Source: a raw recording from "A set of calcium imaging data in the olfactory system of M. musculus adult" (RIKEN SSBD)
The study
In vivo two-photon GCaMP imaging of the adult mouse olfactory system (sensory neuron cell bodies, their axon terminals in glomeruli, mitral/tufted dendrites and cell bodies), comparing activity during nasal airflow and during odors at several dilutions.

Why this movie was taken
It is one of several octylamine 1:100 trials with near-identical captions; it was not chosen for what it shows and may be uneventful. Living, tracheotomized mouse; GCaMP3 in mitral/tufted cells (dendrites in glomeruli, inferred). Artificial sniffing, one cycle per 0.6 s (inferred). Odor name and dilution come from a file label. Exposure lasts 12 s; its time is not recorded, and onset near 55 s is only inferred from sampled trials of the series. Both panels show the same 326 x 24 µm strip, 0.66 µm per pixel. Top: fluorescence (gray, fixed contrast, lightly smoothed). Bottom: dF/F against the 48-53 s mean, 4 µm blur, detector offset not subtracted: black no change, red +30%, yellow +80%, white +150% or more, blue -25%, cyan -50%. 297 frames, 0.094 s apart, each the mean of 3 scans, covering 48.0-75.9 s of an 81 s recording. No motion or bleaching correction.

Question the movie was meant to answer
Does mitral/tufted calcium signal change with octylamine or with the sniff cycle, and if so when and where in the strip?

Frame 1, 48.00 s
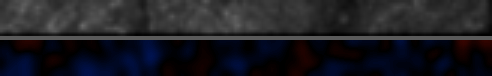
Mitral and tufted cells, the output neurons of the olfactory bulb, send apical dendrites into glomeruli, where sensory axons that share one odorant receptor release glutamate onto them. Periglomerular and short-axon cells shape that drive through inhibition. GCaMP3 reports the calcium that enters these dendrites through glutamate receptors and voltage-gated channels, so it follows spiking and synaptic input with a lag of some hundreds of milliseconds. The strip appears to cross about three patches of labelled neuropil, each roughly 90-110 µm wide and separated by dimmer gaps. These are probably neighbouring glomeruli, with the gaps being borders, unlabelled cell bodies or vessels.

Because the mouse is tracheotomized, airflow through the nose is set by the experimenter. Each artificial sniff can carry odor to the epithelium and may also excite sensory neurons mechanically. Octylamine, an amine, should recruit only glomeruli whose receptors bind it, and lateral inhibition could suppress others.

For now the dendrites look to be at rest: fluorescence is modest throughout, and its departures from the baseline mean are weak, small and of both signs, with no whole patch raised. That mottling is probably mostly photon noise, and a single frame cannot show whether calcium follows the sniff cycle.

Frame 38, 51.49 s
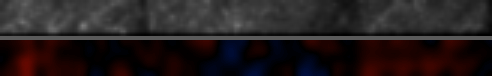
The glomeruli probably already follow the artificial sniff at rest. In all three, mitral and tufted GCaMP3 rises and falls every 0.60 s, by about 3-5% from crest to trough, for nearly six cycles. They do not move in step: the first crests about 0.2 s before the third, and the third about 0.2 s before the middle. The broad rise of the third glomerulus near 51.4 s is one of its regular crests.

Airflow alone can excite sensory neurons, which respond to pressure in the nose [PMC8007577], and mitral and tufted cells can be phasically suppressed by clean air [PMC6597857]. Different mechanical drive, or different inhibition, could set each glomerulus at its own time in the sniff. Sideways tissue movement is far too small to produce this; movement in depth is harder to exclude, but would not easily give three separate timings. No sniff trace confirms the cause.

A slower drift rides on the rhythm in the first glomerulus. Its GCaMP3 lies mostly below its mean until about 49.3 s and mostly above it from 50.5 to 51.5 s, most strongly at the outer end. Shared spontaneous input could lift its dendrites together, but so could a slight focus shift or a change in blood volume.

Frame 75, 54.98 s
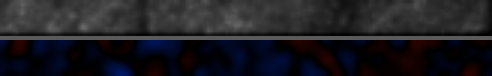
The glomeruli still show no odor response at the edge of the inferred onset window; they keep their resting, probably airflow-driven rhythm. Mitral and tufted calcium in each patch continues to swing by about 3-5% every 0.60 s, and the order holds: first, then third about 0.2 s later, then middle about 0.2 s after that. So stable an order suggests that each glomerulus has its own fixed timing within the sniff, set by its sensory input and local inhibition. The third glomerulus therefore only looks raised when one of its crests is caught; averaged over whole cycles it stays at baseline.

The slow rise of the first glomerulus does not continue. Its cycle-averaged GCaMP3 falls from about 52 s and lies slightly below baseline at 53-54 s, with its usual small crest near 54.8 s. Wandering spontaneous input could do this, as could small changes in focus.

A tiny structure in the dim gap before the third glomerulus flashes at 52.05 s and is almost gone by the next frame. Calcium reported by GCaMP3 should fade more slowly than that, so noise or something passing through focus is likelier than a cell firing.

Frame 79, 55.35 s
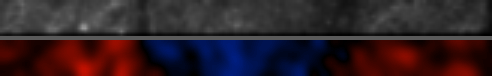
The glomeruli now depart from their resting rhythm, probably the first octylamine-driven activity, since this falls at the inferred onset. Mitral and tufted dendrites in the third glomerulus lead: their GCaMP3 rises across the patch at 55.07 s, when its ordinary crest is due, but then stays near +8-9% through 55.35 s, when it should have fallen below baseline. The first glomerulus remains mixed until 55.16 s, starts rising at 55.26 s and is broadly raised by 55.35 s, including a bright spot that may be a dendrite cut end-on. At rest the first crests before the third, so this reversed order, with a lag of 0.2-0.3 s, is not the airflow sequence; different receptor affinity or sensory drive could explain it.

The middle glomerulus goes the other way, sinking to about 6% below baseline, and further at its centre, when its own crest was due. Periglomerular or short-axon inhibition, recruited by its neighbours, may be silencing tonic firing there. Reduced sensory glutamate release is as plausible: where both were imaged, suppressed mitral and tufted calcium nearly always came with suppressed glutamate [PMC8059884].

This up-down-up pattern, changing at the glomerular borders, argues against a simple tilt in focus.

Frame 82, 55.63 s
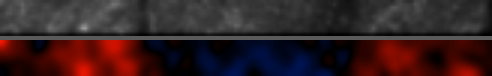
The first odor-bearing sniff now crests and ebbs in the first glomerulus. Its mitral and tufted dendrites climb fast until 55.45 s, hold through 55.54 s and are slightly lower by 55.63 s, as expected if each sniff delivers one pulse of sensory glutamate. The gain is concentrated in the half beside the middle glomerulus, where the bright spot reaches about +30%, while most of the outer part stays weak. Sensory input or responsive dendrites are probably uneven within the glomerulus.

The middle glomerulus is lowest at about 55.35-55.45 s, then recovers partway toward baseline, as if suppression also came in pulses. Its drop began before the first glomerulus rose, so that neighbour's activity cannot have started it, though it could have helped sustain it.

The third glomerulus weakens at 55.45-55.54 s and strengthens again at 55.63 s, about 0.6 s after its first rise and just when its resting rhythm would crest. Its odor response therefore seems to be carried on the same sniff timing it had in plain airflow.

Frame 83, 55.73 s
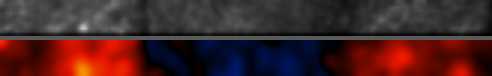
Excitation surges in the first glomerulus as the next sniff arrives. In under 0.1 s, its mitral and tufted dendrites lift GCaMP3 to about +30% across much of the half beside the middle glomerulus. The bright spot reaches roughly +50-60%, while the outer part gains less. So fast a step suggests a fresh burst of sensory glutamate and dendritic spiking, adding calcium before the earlier load had cleared.

The third glomerulus also strengthens, mainly in two spots, to about twice its level of a few frames ago. A second sniff carrying more octylamine could drive both: the first glomerulus turns upward about 0.5 s after its first rise began, close to one cycle at this frame interval, and the third glomerulus is near its usual crest time.

The middle glomerulus remains slightly below baseline, and its recovery has stalled, consistent with continued inhibition or reduced sensory drive. Its sharp border with the surging neighbour makes a shared movement or focus shift less likely.

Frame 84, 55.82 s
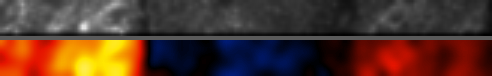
The first glomerulus is now recruited across its whole width, its mitral and tufted cells probably firing a synchronous burst. In under 0.1 s, GCaMP3 in the half beside the middle glomerulus climbs from about +30% to +60-80%, slightly more at the bright spot, and oblique processes, probably dendritic branches, stand out in the raw signal. The outer part jumps from roughly +10-15% to +30-45%, so it is not simply poorly responsive, as I suggested; it joins later and more weakly. Strong octylamine-driven glutamate release, amplified by external tufted cells and shared dendritic glutamate, could produce this all-glomerulus step.

The third glomerulus does not follow: it holds or eases slightly near +20-30% at its strongest spot. Its diverging course argues against one shared airflow signal of equal strength, though sniff input could still trigger both.

The middle glomerulus stays slightly below baseline right up to the border. Its neighbour's large surge has not visibly deepened that suppression, at least not yet.

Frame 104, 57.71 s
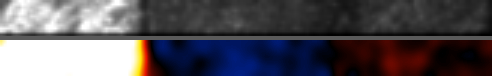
The first glomerulus moves from a burst into strong sustained excitation, renewed by each sniff. Its mitral and tufted dendrites pass +150% in the half beside the middle glomerulus by 56.11 s, and the outer part catches up by 56.48 s. The raw signal, which is not capped there, levels off at roughly +200%. It already carries a ripple: the half beside the middle dips near 56.9 s, and the whole patch near 57.5 s, about one sniff apart. Repeated octylamine sniffs probably renew glutamate release before calcium clears, and slow GCaMP3 smooths the pulses. The half beside the middle peaks near 56.7 s and then slips, while the outer part holds.

The middle glomerulus sinks modestly further, roughly 10-12% below baseline at its centre, easing at 57.43 s, where a crest of its own rhythm falls. So some deepening follows the neighbour's surge, which fits lateral inhibition of tonic firing but does not prove that neighbour is the source.

The third glomerulus pulses too, cresting at 56.39 and 56.95 s, then only weakly near 57.5 s before falling to about +5% at 57.71 s. Its drive fades while the sniff timing persists; adaptation or growing inhibition could explain that, and bleaching alone would not spare its neighbour.

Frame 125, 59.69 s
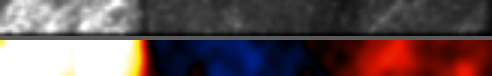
Sniff-timed drive now shows in all three glomeruli. In the first, mitral and tufted calcium ripples by about 20% from crest to trough on its high plateau, with dips near 58.1, 58.7 and 59.3 s in the raw signal and crests between them. Calcium is probably partly cleared between odor pulses. The half beside the middle glomerulus loses about 20 percentage points beneath this ripple, while the outer part declines later and less, as if adaptation or weaker drive reached its dendrites first.

The third glomerulus regains its excitation, so its fade was temporary. Its GCaMP3 crests near 58.1, 58.7 and 59.1 s and is strongest at 59.69 s, just above +30% along an oblique process, probably a mitral or tufted dendrite. A second spot near its outer end follows a similar course. Renewed sensory drive or waning inhibition could explain the rise.

The middle glomerulus remains suppressed, but less deeply, and eases once per sniff, at about 58.0, 58.65 and most clearly 59.2-59.3 s. These easings come about 0.15 s earlier in the sniff than its crests did before odor. Octylamine therefore seems to change when its cells are active as well as how much, through altered sensory timing or inhibition.

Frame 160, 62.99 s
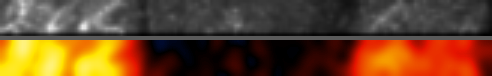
Excitation now shifts between glomeruli, pulse by pulse, while odor is probably still present. Mitral and tufted dendrites in the first glomerulus lose calcium steadily, to roughly +80-110% along their bright processes and about +60% between them, with a crest every 0.60 s and swings of about 18-25%. The half beside the middle glomerulus, recruited first, mostly drops below the display ceiling by 60.5 s; the outer part follows from about 61 s and is below it by 62.1 s. The outer part also crests some 0.1-0.15 s earlier in each sniff, so different dendrites probably receive different drive. Sensory adaptation is a likely cause of the decline: after a longer odor exposure, habituated glomeruli still answered direct nerve stimulation [PMC4585128]. Transmitter depletion or presynaptic GABA-B feedback could add to it.

The third glomerulus strengthens instead, spreading from two spots to nearly its whole width by 61.38 s and reaching roughly +40-60% by 62.42-62.99 s. Its rise argues against bleaching or a simple fall in odor.

The middle glomerulus is back near baseline when averaged over whole sniffs, and swings around it with crests near the third's. Weakening lateral inhibition as the first glomerulus declines could release both neighbours, but slow changes in sensory drive would also fit.

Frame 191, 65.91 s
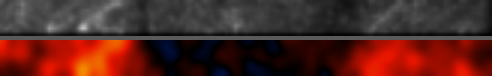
Excitation is now waning in both active glomeruli, before the roughly 67 s odor end implied by the inferred onset, and each sniff still leaves a pulse. In the outer part of the first glomerulus, mitral and tufted calcium falls to about +20% in steps, which are sniff pulses on a declining slope, with crests near 63.1, 63.7, 64.4 and 65.0 s. The half beside the middle glomerulus pulses about 0.2 s later, near 63.4, 64.0, 64.6, 65.2 and 65.8 s, and still holds about +35-45% at the end. The decline and the timing now differ clearly between the halves. Dendrites of different cells may be driven separately there, or the patch may contain two abutting glomeruli.

The third glomerulus peaks near +50-60% at 63.4-63.9 s, then eases to about +20-30%. The shared decline fits receptor adaptation, reduced glutamate release or falling odor delivery, as the timing is uncertain.

The middle glomerulus swings about baseline once per sniff and is slightly low on average near 64.5 s and 65.5 s. These dips are mostly its own troughs, so they say little about whether its neighbours are inhibiting it.

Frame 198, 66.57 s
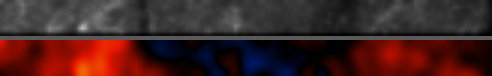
One sniff's pulse passes through the strip while overall drive keeps falling. In the first glomerulus, mitral and tufted dendrites beside the middle glomerulus ebb at 66.0 s, crest at 66.38 s near +40%, with the bright spot higher, and ebb again to about +30% by 66.57 s. That crest is the next in an unbroken series spaced about 0.6 s, so sensory glutamate is probably still being renewed at each sniff and nearly offsets the decline.

The third glomerulus crests near +40% along its oblique process slightly earlier, at about 66.2-66.3 s, then weakens to about +15-20% by 66.57 s. It has crested before this half of the first glomerulus since about 63 s, whereas at rest it crested after it, so the first glomerulus has shifted later in the sniff. Longer delays are expected when odor drive weakens, though changing inhibition could do the same.

The middle glomerulus is low at 66.2-66.3 s, reaches baseline at 66.38-66.47 s and dips again at 66.57 s. This is its own pulse, following the third's, and not a simple mirror of its neighbours.

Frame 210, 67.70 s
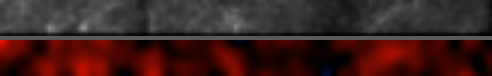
Octylamine drive is probably ending: excitation collapses in the first glomerulus while suppression lifts in the middle one, close to the inferred 67 s odor end. Mitral and tufted dendrites beside the middle glomerulus dip at 66.7 s and crest at 66.95-67.04 s, with the bright spot near +50%. From 67.13 s they lose calcium quickly, to about +10-20% by 67.70 s. So fast a fall suggests that continued input, more than slow clearance, had been sustaining this half.

That crest closes a long series spaced about 0.6 s. At the next one, due near 67.6 s, the fall only slows, so that sniff probably brought much less effective odor.

The middle glomerulus stays at or below baseline until 66.95 s, is clearly above it from 67.13 s and holds about +5-7%, before most of its neighbour's fall and without its usual trough. Loss of odor-driven inhibition, returning tonic firing or restored airflow drive could explain this.

The third glomerulus eases to about +10%, nearer +15-20% at its main spot, without a matching collapse.

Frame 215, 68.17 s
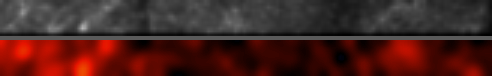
The first glomerulus fires again after almost falling silent, so either octylamine drive had not ended or its end is followed by a rebound. Its mitral and tufted dendrites sink to roughly +5-10% by 67.98 s. Within the next 0.2 s GCaMP3 climbs across the whole patch to about +20-35%, with the bright spot near +45% and oblique processes standing out again. The outer part rises together with the half beside the middle glomerulus, unlike at onset, which suggests a shared synaptic burst. Lingering odor, release from adaptation or inhibition, or an off-response could trigger it; glomeruli with off-responses are known but rare [PMC3578271].

The third glomerulus fades to about +6%, then rises more modestly, to about +20-25% at its main spot. Near-joint timing fits a common sniff, two cycles after the last clear crest near 67.0 s, with only a weak pulse between.

The middle glomerulus stays about 5-7% above baseline throughout and does not visibly drop as its neighbours rise, so renewed inhibition is not apparent at this step.

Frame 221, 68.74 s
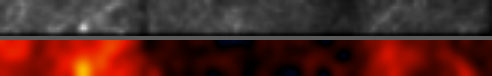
Mitral and tufted cells in the first glomerulus fire a second, stronger burst one sniff after the last, so the renewed activity is a series of sniff-timed pulses and not a single rebound. Their GCaMP3 crests near 68.27 s, ebbs to about +10-20% across much of the patch by 68.45-68.55 s, then jumps to roughly +30-45% at 68.74 s. The gain is greatest along the oblique processes beside the middle glomerulus, with the bright spot near +65%; the outer end barely ebbs. Lingering octylamine, airflow acting on sensitized sensory neurons, or release from adaptation could all be paced this way.

The third glomerulus dips and recovers alongside, to about +25-30% at its main spot, close to its usual time in the sniff.

The middle glomerulus runs opposite: raised to about +11% at 68.36-68.45 s, then near +4% as its neighbours rise. It crested at this same time in the sniff before any odor, so it has probably returned to its resting, airflow-driven timing. The opposition therefore need not mean that the burst next door is inhibiting it.

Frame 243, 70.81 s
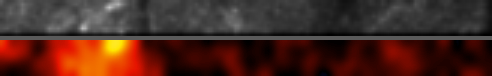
Mitral and tufted cells in the first glomerulus are driven harder again, once per sniff, well after the inferred odor end. Beside the middle glomerulus, GCaMP3 crests at 68.83, 69.40, 70.06 and 70.62 s, about 0.6 s apart. These crests grow to about +70% at 70.06 s, with the oblique process above +80%, and are ebbing by 70.81 s. Both halves now crest together, about 0.2 s later in the sniff than on the odor plateau. A slow build over several sniffs fits recovery from adaptation or block while octylamine clears, and weaker odor would also lengthen the delay; an off-response or late odor remain possible.

Drive also becomes more local. The outer part peaks near +28% at 69.40 s and then fades, and the oblique process outshines the bright spot from 70.15 s, so different dendrites probably carry different shares of the burst.

The third glomerulus crests weakly with each pulse, to about +12-15%. The middle one crests in between, near 69.1, 69.8 and 70.3 s, at +8-9%. That is its resting timing, so the opposed rhythm is regular but probably reflects airflow more than inhibition from its neighbour.

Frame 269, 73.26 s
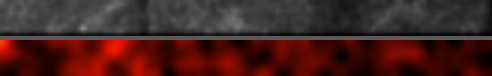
Excitation in the first glomerulus declines sniff by sniff. Beside the middle glomerulus, mitral and tufted calcium crests at 71.19 s near +55%, with the oblique process near +85-100%, then at 71.85 s near +45%, 72.41-72.51 s near +42% and 72.98 s near +31%, ebbing between them and reaching roughly +10-30% by 73.26 s. Every cycle is present, spaced about 0.6 s. Shared, sniff-driven input that weakens with each cycle, perhaps as octylamine clears, would fit.

The third glomerulus strengthens modestly at the same times, by a few percent.

The middle glomerulus alternates with them, cresting near 71.5, 72.1, 72.6 and again toward 73.3 s at about +10% and falling to +3-5% at the others' crests. This is the timing it had before odor, so airflow-driven input or tonic firing gated by the sniff explains it at least as well as lateral inhibition does. Tissue movement in depth at each sniff could contribute.

A small outer-edge spot in the first glomerulus stays near +25-35% while the rest declines, so its dendrites are probably driven separately.

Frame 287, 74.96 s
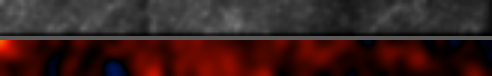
Mitral and tufted cells in the first glomerulus are losing their excitation, consistent with octylamine drive finally running down. Beside the middle glomerulus, weak pulses remain near 73.65 and 74.1 s, reaching about +19% and +14%. GCaMP3 then falls to near baseline by 74.5-74.96 s, and the oblique process fades. The sniff still arrives, but it hardly moves these dendrites any more. A small area beside the process drops slightly below baseline from about 74.4 s, perhaps through local inhibition, though a slight tissue shift could also dim it.

The middle glomerulus keeps its own pulse, cresting at 73.36, 73.92 and 74.49 s near +13-15% with troughs at +6-9%, so its average level is creeping up and exceeds most of the first. Release from inhibition or rebound firing could explain the rise, but a slow drift would too. The pulse itself shows that its input from airflow, or a sniff-linked movement, continues.

The third glomerulus keeps only weak activity, about +5-8% on average. The outer-edge spot in the first glomerulus persists near +30-40%, supporting separate drive to those dendrites, although movement at the strip's edge could mimic it.

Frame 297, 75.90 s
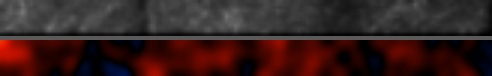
The middle glomerulus, suppressed early in the odor response, now carries the most widespread activity, and it pulses with the sniff. GCaMP3 in its mitral and tufted dendrites crests at 75.15 s near +18%, falls to about +8% by 75.43 s and crests again at 75.71 s near +14%. These are the next two beats of a rhythm it has kept, at the same time in the sniff, since about 68 s. Airflow-driven input or sniff-gated tonic firing freed from inhibition could lift it; slow focus drift could add to the raised average.

The first glomerulus has no new burst. Beside the middle glomerulus, a small area stays several percent below baseline, so it is not a passing flicker; local inhibition or a slight tissue shift remains possible. Its outer-edge spot persists near +30%, and the third glomerulus stays weakly active.

Overall, the strip shows a strong, glomerulus-specific response beginning near the inferred onset, with opposite changes in neighbours. Calcium also follows a 0.60 s rhythm in all three glomeruli, before, during and after odor, which is very probably sniff locking, although no sniff trace confirms it.

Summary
Mitral and tufted cells receive sensory glutamate in glomeruli, each dedicated to one receptor, while local interneurons inhibit them. GCaMP3 reports the resulting dendritic calcium, smoothed and delayed. The strip appears to cross three glomeruli. Before odor, all three pulsed weakly every 0.60 s, each at its own time in the cycle. The third departed from this rhythm at about 55.07 s, and the first followed from 55.26 s, surging at 55.7-55.8 s and levelling off near +200% by about 56.6 s. The middle one sank to about 7-9% below baseline on average, 10-12% at its centre, and returned close to baseline by about 60 s. The first declined from about 57-60 s, while the third kept growing and peaked near 63.4-63.9 s. Adaptation or changing inhibition could explain these separate courses. The first nearly fell silent at 67.98 s, just after the middle had risen above baseline, but then fired once per sniff, strongest at 70.06 s and fading by 74.5 s. The middle glomerulus ended raised, still pulsing.

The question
Yes to both parts, with limits. Calcium clearly changes near the inferred odor onset: compare 48.00 s with 55.73 and 62.99 s. The first glomerulus responds most, the third moderately, and the middle is modestly suppressed, mainly at 55.2-59 s. Three repeat trials show the same late course, and two that include the onset show the same early one. Attributing these changes to octylamine remains inference, because odor timing was not recorded and no odor-free trial is shown, though the seven seconds before onset contain the rhythm and no such response.
Calcium also follows a 0.60 s cycle: swings of about 3-5% in all three glomeruli at rest, about 20% in the first during odor and about 20% in its later bursts. At rest the first crests about 0.2 s before the third and 0.4 s before the middle. The period equals the artificial sniff, and in two repeat trials the odor onset shifts together with the rhythm, as machine-timed sniffing would predict. Sideways movement is far too small to cause it. Movement in depth at each sniff cannot be excluded, and no sniff trace is available.

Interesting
1. The middle glomerulus changes its timing as well as its level. It crests last in the cycle at rest, about 0.15 s earlier during odor, and returns to its resting time by 68.2 s, in all four trials. Its alternation with the first glomerulus after odor is therefore mostly its ordinary timing. Confidence is high for the shift, low for the cause: lateral inhibition, altered sensory timing or reduced glutamate release, which accompanies most such suppression elsewhere [PMC8059884]. Test it with odor-free trials, glutamate imaging in the same glomeruli, and blocked GABA receptors.

2. The first glomerulus fires again, once per sniff, at 68.2-74 s after almost falling silent. All four trials show it, so it is not chance. It could be recovery from adaptation or block as odor clears, lingering odor, or an off-response. Test it with recorded odor concentration, different odor durations and dilutions, and simultaneous imaging of sensory axon terminals.

3. The two halves of the first glomerulus behave differently. The half beside the middle is recruited first, declines first and, by 63-66 s, crests about 0.2 s after the outer half, with a step between them. Afterwards it carries most of the late bursts, and a small outer-edge spot outlasts them. Different cells, such as tufted and mitral, may receive different drive, or two glomeruli may abut. Confidence is good for the difference, low for its cause. Test it with volume imaging of the whole glomerulus and sparse, cell-type-specific labelling.

